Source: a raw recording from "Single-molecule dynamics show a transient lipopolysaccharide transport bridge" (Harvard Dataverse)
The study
The authors label one subunit (LptA, B, C, D or E) of the machine that carries LPS from the inner to the outer membrane and film single molecules in bacteria, inferred to be live Escherichia coli.

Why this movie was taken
It is one of a series with arabinose-inducible LptC(G153R), a mutant with disrupted LptA binding, at doses labelled 0, 1, 5, 15 and 30; this is dose 1 (concentration unknown). Yellow to white: labelled LptC, an inner-membrane-anchored subunit (tag and dye unknown; whether the mutant copy is itself labelled is not stated). Blue: cell bodies from one inverted phase-contrast still taken about 23 s earlier, repeated in every frame and possibly offset. TIRF lights only the coverslip side. 150 frames, 0.10 s apart, 0 to 15.2 s of a 51 s recording; 30.7 µm spot-rich crop, 0.080 µm per pixel. Smoothed, static background subtracted, fixed contrast; no bleach or drift correction. No stimulus during filming. Spots can vanish by bleaching, blinking or leaving the lit zone; some may be dye on the glass. Brightness and counts are not comparable between movies.

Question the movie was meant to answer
How do individual LptC molecules move in cells carrying inducible LptC(G153R), at each arabinose dose?

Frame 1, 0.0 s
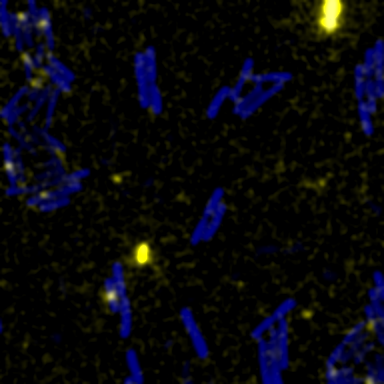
LPS is made at the inner membrane of Gram-negative bacteria but is needed on the outer face of the outer membrane. In E. coli, the LptB2FG ATPase extracts LPS and passes it to LptC, which is anchored in the inner membrane by a single helix that packs between LptF and LptG (PMC9972910). LptC's periplasmic domain hands it on to LptA, and LptA links to LptD/E in the outer membrane, forming a protein bridge. From that model, LptC within a complete bridge should be held nearly in place, while LptC without a bridge should diffuse in the inner membrane. G153R disrupts LptA binding, so inducing this mutant at a low dose probes whether losing that contact frees molecules. If the labelled copy is wild type, the mutant might instead compete for LptB2FG sites.

At this first instant, LptC appears as sparse, compact spots in the crowded left colony, in the lower right colony and on the outermost of a trio of touching rods, while the isolated rods and pairs show no clear spot. This probably reflects sparse labelling and the thin lit zone rather than absence of LptC. Two intense bodies are far too bright for single molecules: one fills a rod's outline and is probably a dead, dye-loaded cell, and the other lies outside any outline and is probably debris. Faint off-cell spots may be dye on glass. One frame cannot separate held from mobile molecules.

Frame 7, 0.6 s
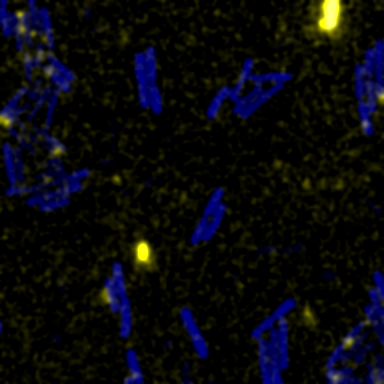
LptC shows mixed behaviour within half a second: some molecules stay local, some slide along the cell, and others are lost from view within a few frames. On the touching rods, bright LptC persists on the short outer rod's flank throughout, dimming by about half and shifting only about 0.3 µm. That is probably slow or confined motion, although two molecules trading brightness could look the same. A second LptC appears at the long rod's tip at 0.2 to 0.4 s and is lost by 0.5 s. In the crowded colony, LptC on one edge cell slides about 0.6 µm along the rod within 0.3 s and then disappears, while signal near another cell's end brightens at 0.4 s and remains within a small area. Another spot lower in the colony is gone by 0.1 to 0.2 s.

Local persistence fits LptC held in a bridge, and sliding or rapid loss fits free diffusion in the inner membrane, but bleaching, blinking or leaving the lit zone could also end a spot. A faint off-cell spot flickers in place, supporting dye stuck to glass, so immobility alone does not prove bridge attachment. These few spots cannot show whether G153R frees LptC.

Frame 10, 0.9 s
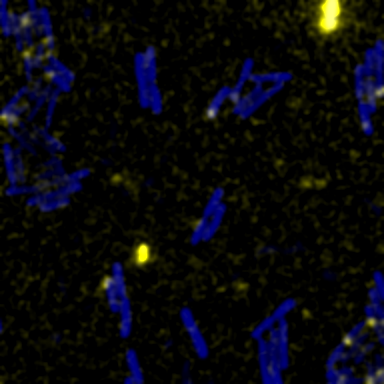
LptC still shows both local and displaced behaviour. In the large lower right colony, one LptC spot stays within roughly 0.1 µm through all four frames, as expected if it is held in a bridge, although a molecule stuck to the glass would look the same. The signal at the left colony's edge also persists, with only a small shift.

On the touching rods, the flank LptC dims and slides about 1.2 µm along the short outer rod between 0.6 and 0.9 s, passing an intermediate position at 0.8 s and brightening as it arrives. That weakens my earlier reading of slow or confined motion: LptC is probably diffusing along the inner membrane. A one-helix test protein diffuses at about 0.4 µm²/s in E. coli (PMC4276291), so this run is fast but possible; one molecule fading as another lights up would also fit, given the dim frames.

A spot lower in the left colony weakens and is gone by 0.8 s, while LptC becomes clear at one pole of a rod in the small cluster at 0.9 s, after only faint signal there. Such appearances could be molecules entering the lit zone or dye blinking on, so none of this yet isolates an effect of G153R.

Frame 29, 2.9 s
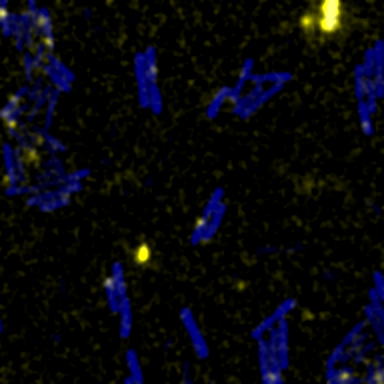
LptC now shows two behaviours over seconds: molecules that keep one place, and others lost within a few frames. On a flank of the central pair, LptC is present in almost every frame from 0.9 to 2.9 s within roughly 0.2 µm, the first sustained hold on that pair. Near one rod's end in the right-hand colony, dimmer LptC also stays within about 0.2 µm throughout. Both are expected of LptC in a bridge, though glass-bound dye could look alike. On the touching rods, the LptC that slid along the flank stays near its new site, goes dark at about 1.7 to 1.8 s and re-lights there by 1.9 s, as a paused, blinking molecule would, though successive molecules could share the site. In the large lower right colony, the steady LptC wanders within about 0.4 µm from about 1.5 s and is dark by 2.2 s.

In the small cluster, two LptC signals sit about 1 µm apart on the same rod end at 1.1 to 1.3 s and again at 1.7 s, so the movement near that pole involves at least two molecules; the pole is dark by 2.8 s. A broad patch in the left colony at 2.9 s may be fast diffusion blurred during exposure, or several molecules. Held LptC evidently coexists with mobile LptC at this dose; whether G153R sets the balance remains unknown.

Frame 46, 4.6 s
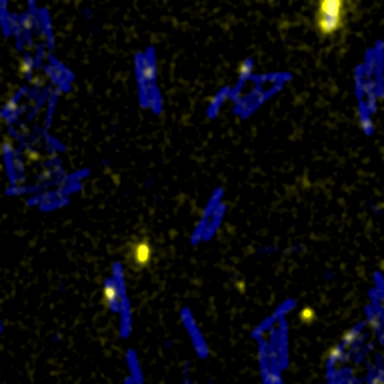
LptC mostly lingers locally over this interval, and some of it creeps through the membrane. At the lower edge of the left colony, one LptC stays visible from 3.0 to 4.3 s while creeping about 0.9 µm toward a rod end, then is lost. An off-cell spot brightens at 3.1 s and holds its position, so stage drift does not explain the shift. This looks like slow inner-membrane diffusion. LptC near a rod's end in the right-hand colony stays within about 0.2 µm, as expected of a bridge-held molecule.

On the touching rods, LptC stays on the flank until about 4.3 s, and a second signal about 0.8 µm away is lit beside it from 3.3 to 4.1 s. At 4.5 to 4.6 s a spot about twice as bright sits some 0.7 µm along the flank, perhaps two molecules meeting. My single held, blinking molecule is therefore too simple: at least two molecules contribute.

On the central pair, LptC stays within about 0.5 µm until 4.0 s and is gone by 4.2 s, ending a hold of about 3 s through bleaching, blinking or departure. Whether the slow-moving molecules reflect G153R's weakened LptA contact cannot be judged from this dose alone.

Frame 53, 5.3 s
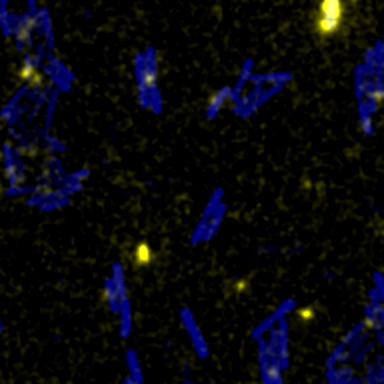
LptC on the upper central pair moves and then settles. It shifts roughly 0.6 µm along the cell by about 4.9 s, dims, then brightens again and stays nearly in place to 5.3 s. That could be a diffusing LptC slowing as it is captured by LptB2FG or a bridge, but it was near this same place at 4.3 s, so a wandering confined molecule, or a second molecule taking over, would look the same.

On the touching rods, flank LptC holds within about 0.2 µm until 4.9 s, then loses brightness in steps over about 0.3 s, leaving a weaker signal close to the same site. It had been about twice as bright as the LptC seen on this flank from 3 to 4 s, so the steps probably reflect two molecules in one place bleaching or blinking one after another, though release of one is possible.

LptC near the end of the small cluster's upper rod dims sharply just after 4.6 s and is gone by 4.8 s. On the neighbouring rod, LptC already faintly lit at 4.6 s strengthens and stays within about 0.3 µm; cells do not share an inner membrane, so this is another molecule. LptC near the right-hand colony's rod end stays, with dimming, supporting a held molecule there. The effect of G153R remains unresolved.

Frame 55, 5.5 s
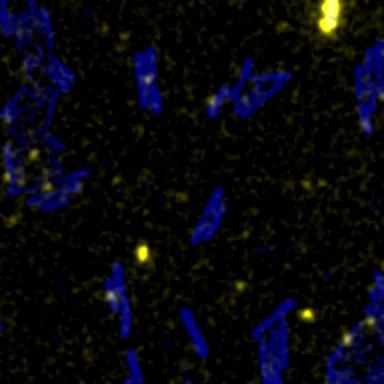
LptC turns over quickly at several sites here while holding still at others, so mobile or short-lived signals and held ones still coexist. In the upper left colony, the bright pair of LptC signals fades sharply by 5.4 s and is gone at 5.5 s, with no resolved path away. Fast diffusion, loss from the lit zone or bleaching would all fit. LptC on the lower rod group also holds until 5.4 s, then vanishes within one frame.

LptC on the upper central pair stays in place but dims, which extends its pause without proving capture by LptB2FG or a bridge. In the lower right colony, one LptC persists while another appears about 2 µm away at 5.4 s and brightens there, probably by dye recovery or local arrest, since LptC had been lit near that place until about 5.1 s.

On the touching rods, the weak flank signal recovers, brightening about 0.3 µm inward by 5.5 s. Blinking or a short excursion of the remaining LptC fits, though a second molecule remains possible.

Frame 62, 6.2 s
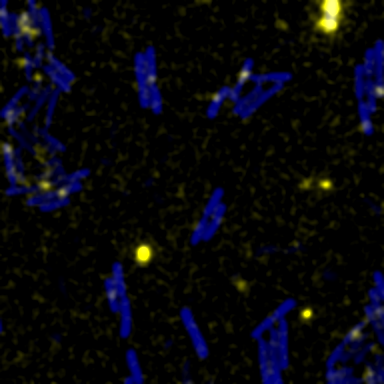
LptC gives its clearest side-by-side contrast so far between travelling and local behaviour. At the lower edge of the left colony, one LptC starts near a rod's end at about 5.6 s and progresses about 1.2 µm along the cell by 6.2 s, in steps of about 0.1 to 0.5 µm. That is probably free diffusion in the inner membrane, though overlapping cells could mix two molecules. A neighbouring LptC stays within about 0.3 µm, as expected if bridge-held or confined, and off-cell spots stay put, so drift cannot explain the difference.

On the touching rods, LptC appears about 1 µm toward a pole at 5.6 s while fainter signal remains at the original site to about 5.8 s; the new site fades by 6.0 s and the original one brightens again. Because both sites are lit together, two molecules explain this better than one molecule on a short excursion.

LptC also appears on the upper rod of the small cluster at 6.0 s and stays there. Whether G153R freed the traveller remains unknown.

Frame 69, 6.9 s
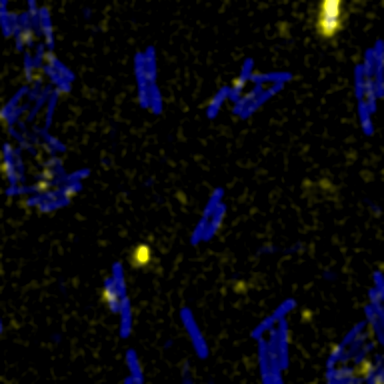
LptC on the upper rod of the small cluster is not simply staying put, as I suggested at 6.2 s. It holds within about 0.2 µm to 6.4 s, dims, moves through intermediate positions at 6.5 and 6.6 s, and from 6.7 to 6.9 s sits about 0.8 µm away along the same rod. The resolved path makes one LptC that leaves a pause, diffuses and pauses again the likeliest reading, although a second molecule lighting up is not excluded.

At the left colony's lower edge, the traveller turns back, retreating about 0.5 µm by 6.4 s before it fades, and signal is again near that place at 6.9 s. Reversal is what undirected diffusion predicts. Its neighbour weakens but is clear again by 6.7 s at nearly the same place, which favours a held or confined, blinking LptC. On the touching rods, LptC stays within about 0.3 µm and brightens from 6.7 to 6.8 s, while the upper central pair loses its LptC by 6.5 s, after a pause of about 1.5 s. In the lower rod group, one LptC appears in place, lasts about 0.3 s and vanishes.

Off-cell spots also flicker in place, so brightness changes alone cannot mark bridge capture or release, or a G153R effect.

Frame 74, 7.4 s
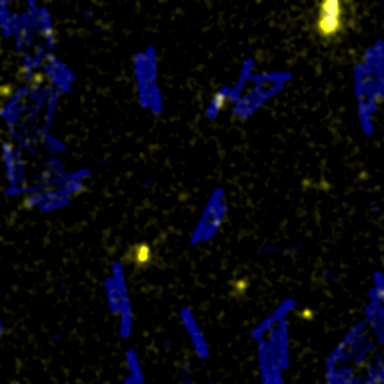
LptC near the right-hand colony's rod end, present since the first frames, fades over about 0.3 s and is gone by 7.2 s. It had stayed within about 0.2 µm for some 7 s, the longest hold so far and the best candidate for bridge-held LptC, although the end could be bleaching as easily as release.

LptC on the lower-left rod of the small cluster creeps along its cell. It is faint near mid-cell at 6.9 s, then brightens and shifts about 0.6 µm toward the cluster by 7.4 s. That probably reflects slow or confined inner-membrane diffusion; off-cell spots stay put, though a second molecule lighting up would also fit. The upper rod's LptC, lost by 7.0 s, is a different molecule, since both rods carried signal at 6.9 s.

At the left colony's lower edge, the local LptC blurs at 7.1 s, returns within about 0.3 µm by 7.3 s, then is gone at 7.4 s, favouring confined motion or blinking followed by bleaching or release. LptC at a nearby rod end lingers from 7.1 s, and the central pair's other flank stays lit at one spot with fluctuating brightness, as bridge-held molecules might. The touching rods' flank LptC fades over about 0.3 s without a resolved path. No G153R effect can be assigned.

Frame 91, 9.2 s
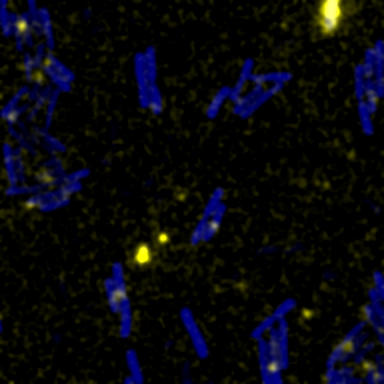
LptC shows prolonged local residence alongside briefer visits. At one rod end on the left colony's lower edge, the molecule noted from 7.1 s recurs at every sampled time to 9.2 s within about 0.3 µm. That suits LptC held in a bridge, although replacement molecules or dye on glass would look similar. The central pair's flank stays lit to 8.5 s, strongest at about 8.0 to 8.3 s, goes dark at about 8.6 to 8.8 s and re-lights within roughly 0.4 µm by 9.0 s, so it probably blinks while held or confined.

The small cluster's creeping LptC stops advancing, holds near its 7.4 s position to about 8.1 s, then drifts back about 0.5 µm and lingers there to 9.1 s before it is lost. Moving back and forth on one stretch of the rod points to confined diffusion more than to a single capture, though a second molecule remains possible. In the left colony, one short rod's LptC lasts only about 0.6 s.

The touching rods recover a broad signal by 9.2 s, perhaps a mobile LptC or more than one molecule. A bright off-cell spot appears abruptly then too, so sudden appearance alone cannot show LptC arrest or a G153R effect.

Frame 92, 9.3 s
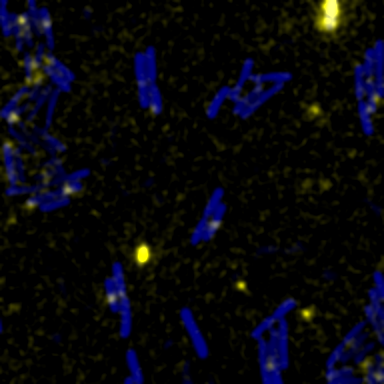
Over this single 0.1 s step, LptC holds its place at several sites while its signal redistributes at others. On the central pair, flank LptC stays within about 0.2 µm, and the left colony's lower-edge molecule also remains in place, though weaker. Both still fit bridge-held or confined LptC.

On the touching rods, the broad signal resolves into a brighter spot about 0.6 µm toward the outer flank, with a faint remainder behind. One mobile LptC could cover that distance, but the remainder and the shift across the abutting cells make two molecules at least as likely. Near the left colony's lower edge, LptC lights up on another part of the rod cluster, about 3 µm from the lingering molecule, so it is probably a separate molecule.

The bright off-cell spot vanishes as others brighten elsewhere, probably through blinking or brief contact with the glass. Single-frame losses on cells therefore cannot be read as bridge release or a G153R effect.

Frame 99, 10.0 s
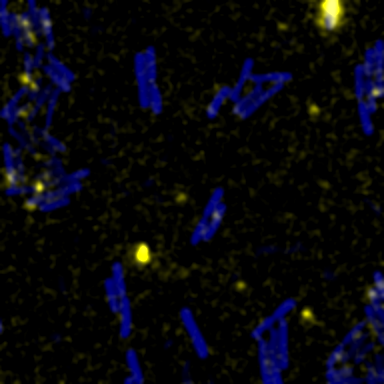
LptC again divides into a long-held molecule and ones that creep. At the left colony's lower edge, the rod-end LptC stays within about 0.15 µm, extending its residence to almost 3 s, which strengthens the bridge-held reading without excluding glass-bound dye. Nearby, another LptC fades between 9.4 and 9.6 s. A bright one then appears about 1.8 µm away by 9.8 s and drifts some 0.5 µm along the cluster by 10.0 s. That gap makes a separate molecule likelier, and the later drift, while off-cell spots stay put, suggests slow inner-membrane diffusion. Higher in the colony, signal shifts inward by about 0.8 µm in small steps, although crowding could mix molecules.

On the central pair, flank LptC vanishes at 9.6 s, returns at nearly the same place by 9.8 s, then dims while shifting slightly; blinking of a loosely confined molecule fits best. The touching rods lose their clear LptC signal by 9.8 s, through bleaching, blinking or departure. None of this identifies molecules freed by G153R.

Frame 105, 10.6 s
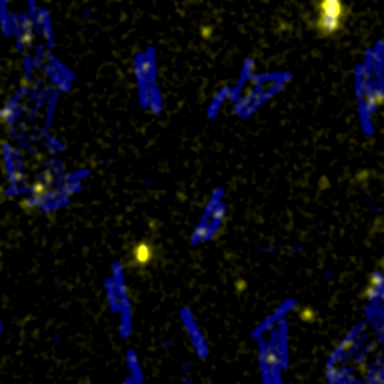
LptC that was creeping along the left colony's lower edge now stops, staying within about 0.1 to 0.2 µm from 10.0 to 10.6 s. That could be a diffusing LptC captured by LptB2FG or a bridge, although the half-micron shift in the last note may have been only brief wandering. The neighbouring rod-end LptC dims from about 10.4 s but is still faintly lit at its site at 10.6 s, so its residence, now about 3.5 s, has not clearly ended.

Where the lower right colony's upper rods meet, LptC signal alternates between two sites about 1 µm apart, then occupies both by 10.4 to 10.6 s. Two locally held, blinking molecules fit better than one molecule shuttling. The central pair likewise shows two LptC molecules about 2 µm apart at 10.6 s: the flank one, still in place, and another on the opposite flank, faint from 10.2 s and brighter from 10.5 s.

Higher in the left colony, LptC lingers until 10.5 s and is then lost without a resolved path. Residence still varies widely, but no pause can be tied to wild-type or G153R LptC.

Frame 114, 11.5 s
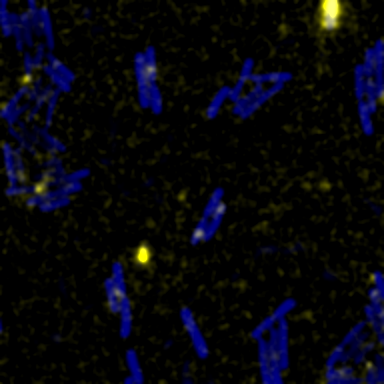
LptC at the left colony's lower edge stays arrested: it holds within about 0.1 µm throughout, extending its pause to roughly 1.5 s. That makes brief wandering less likely and favours capture by LptB2FG or a bridge, though adsorption to glass cannot be excluded.

Where the lower right colony's upper rods meet, both LptC sites are lit together from 10.6 to 11.1 s, strengthening the two-molecule reading. One is lost by 11.2 s and re-lights by 11.5 s near its old place, so that loss is better read as blinking than bleaching, while the other dims. The central pair's upper flank LptC weakens at 11.0 to 11.1 s and is dark at 11.2 s, then re-lights and sits about 0.6 µm further along by 11.5 s, as a slowly creeping, blinking molecule would. LptC on the opposite flank stays lit throughout, within about 0.4 µm.

Other LptC is looser. On the upper central pair it shifts within roughly 0.5 µm, and on the small cluster's upper rod it is clear only from 10.8 to 11.0 s. In the lower rod group, LptC recurs locally until 11.4 s, then vanishes within one frame. An off-cell spot fades too, so bleaching could explain these losses as well as release, whether or not G153R is involved.

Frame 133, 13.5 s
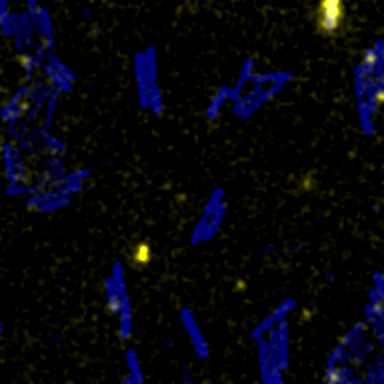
LptC shows long holds, recurrent local signal and dropout together, with little resolved travel. At the left colony's lower edge, the arrested molecule stays within about 0.1 µm until 12.1 s, extending its pause to a little over 2 s, and is gone by 12.3 s. A neighbour about 1.8 µm away is lit throughout 11.5 to 12.7 s, so its bright signal at 12.4 s is not the arrested molecule relocating. It re-lights locally at 13.2 s, suggesting blinking while confined.

In the right-hand colony, one LptC appears at 11.8 s, reaches full brightness within about 0.2 s and holds within about 0.1 µm to 13.5 s, as if bridge-held, while another shifts about 0.5 µm and disappears briefly. The small cluster's two LptC signals, about 2.3 µm apart on different rods, are lit together repeatedly between 12.0 and 13.2 s while trading brightness, so they are two molecules.

The central pair loses one LptC by 12.3 s, but its other flank re-lights at 12.5 to 13.0 s. On the touching rods, signal weakens, then is clear about 1 µm further along by 13.5 s, from diffusion or replacement; two adjacent rods are lit at 13.2 to 13.3 s. Bleaching still mimics release, so G153R's contribution stays unresolved.

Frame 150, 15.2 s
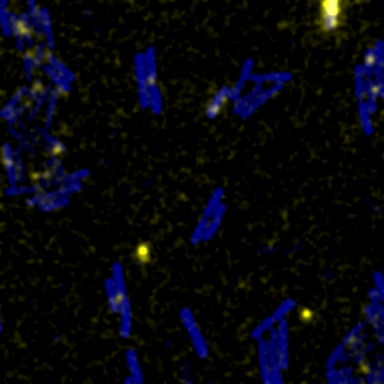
LptC ends the movie still split between held molecules and slowly wandering ones. In the right-hand colony, the upper LptC remains at the same site within about 0.1 µm, so its residence from 11.8 s now reaches about 3.4 s, as expected in a bridge, while its neighbour ends roughly 0.7 µm from its 13.5 s position.

In the left colony, LptC re-lights by 14.1 s on a rod end that had also been lit up to 13.5 s, and creeps about 0.7 µm toward the pole by 15.2 s, probably by confined inner-membrane diffusion.

The small cluster's lower-left rod carries two LptC signals about 1.5 µm apart from 14.4 s until the inner one weakens at 15.2 s. Two molecules can therefore share that rod, which makes my single creeping molecule at 7.4 s less certain. On the upper central pair, LptC shifts about 0.6 µm from 14.3 to 14.6 s, then pauses, perhaps captured.

An off-cell spot also brightens in place. Whether G153R shifts this balance needs labelled-copy identity and comparison across doses.

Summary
In the established model, LptB2FG extracts LPS and passes it to membrane-anchored LptC. LptC hands it to LptA, which bridges to LptD/E in the outer membrane. LptC in a bridge should stay nearly still, and LptC outside one should diffuse in the inner membrane.

LptC showed both behaviours throughout, with no steady shift between them. In the right-hand colony, one LptC stayed near a rod's end within about 0.2 µm from the first frames to about 7.1 s, and another kept its site within 0.1 µm from 11.8 to 15.2 s. At the left colony's lower edge, one LptC probably travelled about 1.2 µm by 6.2 s and then turned back, another held a rod end within about 0.3 µm from 7.1 to at least 10.6 s, and a third crept about 0.5 µm, then stayed put from 10.0 to 12.1 s. Signal on the touching rods and central pair repeatedly faded and recovered, and two signals were often lit at once, so blinking and several molecules both contribute. Many losses showed no path, so bleaching and departure cannot be separated.

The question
The movie answers this partly. At dose 1, LptC is mixed: a few molecules stay local for 2 to 7 s, many wander within about half a micron and pause, and a few probably travel a micron or more. Most trackable LptC is not fully still. Its mean squared displacement rises from about 0.04 µm² at 0.1 s to 0.19 µm² at 1 s, flattening as confined motion does, while equally bright off-cell spots stay near 0.01 µm². The early slope gives roughly 0.08 µm²/s, slower than a one-helix test protein in E. coli at about 0.4 µm²/s (PMC4276291), but linking by short steps misses the fastest molecules. Off-cell spots held position, so drift does not explain travel, but immobility alone does not prove bridge attachment.

The proportions, and whether G153R changes them, are not answered. The same rough tracking gave about 0.06 to 0.07 µm²/s in two uninduced movies, 0.10 in a second dose 1 movie and 0.07 in one dose 30 movie, with no dose trend. One or two small fields per dose cannot exclude an effect; that needs fuller tracking and the labelled copy's identity.

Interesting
LptC sometimes moves and then stops (4.6 to 6.4 s on the upper central pair; 6.4 to 6.9 s on the small cluster's upper rod; 9.8 to 12.1 s in the left colony). This could be capture by LptB2FG or by a complete bridge. Confidence is low to moderate, since a chance pause or second molecule fits too. Tracking with state-switching analysis, plus LptA depletion or LptC that cannot bind LptB2FG, would test it.

LptC signal returns to similar places, notably on the touching rods' flank (0 to 9.3 s) and on the central pair's two flanks (0.9 to 4.0 s and 6.9 to 13.0 s). These might be sites where bridges cluster or reassemble. Confidence is low because blinking explains much of it, and some of these signals also creep. Recurrence in fixed cells and two-colour imaging with LptD would test it.

LptC differs between cells: the lone rod near the lower middle stays at background apart from one 0.1 s flash at 13.8 s, while the touching rods light repeatedly. Arabinose promoters can switch on unevenly at sub-saturating doses (PMC3935871), but nearly all rods in the uninduced control movies also carry labelled LptC, so the label does not appear to need arabinose. Uneven labelling or contact with the lit zone is likelier. Confidence is low; a uniform membrane dye with a per-cell induction reporter would test it.

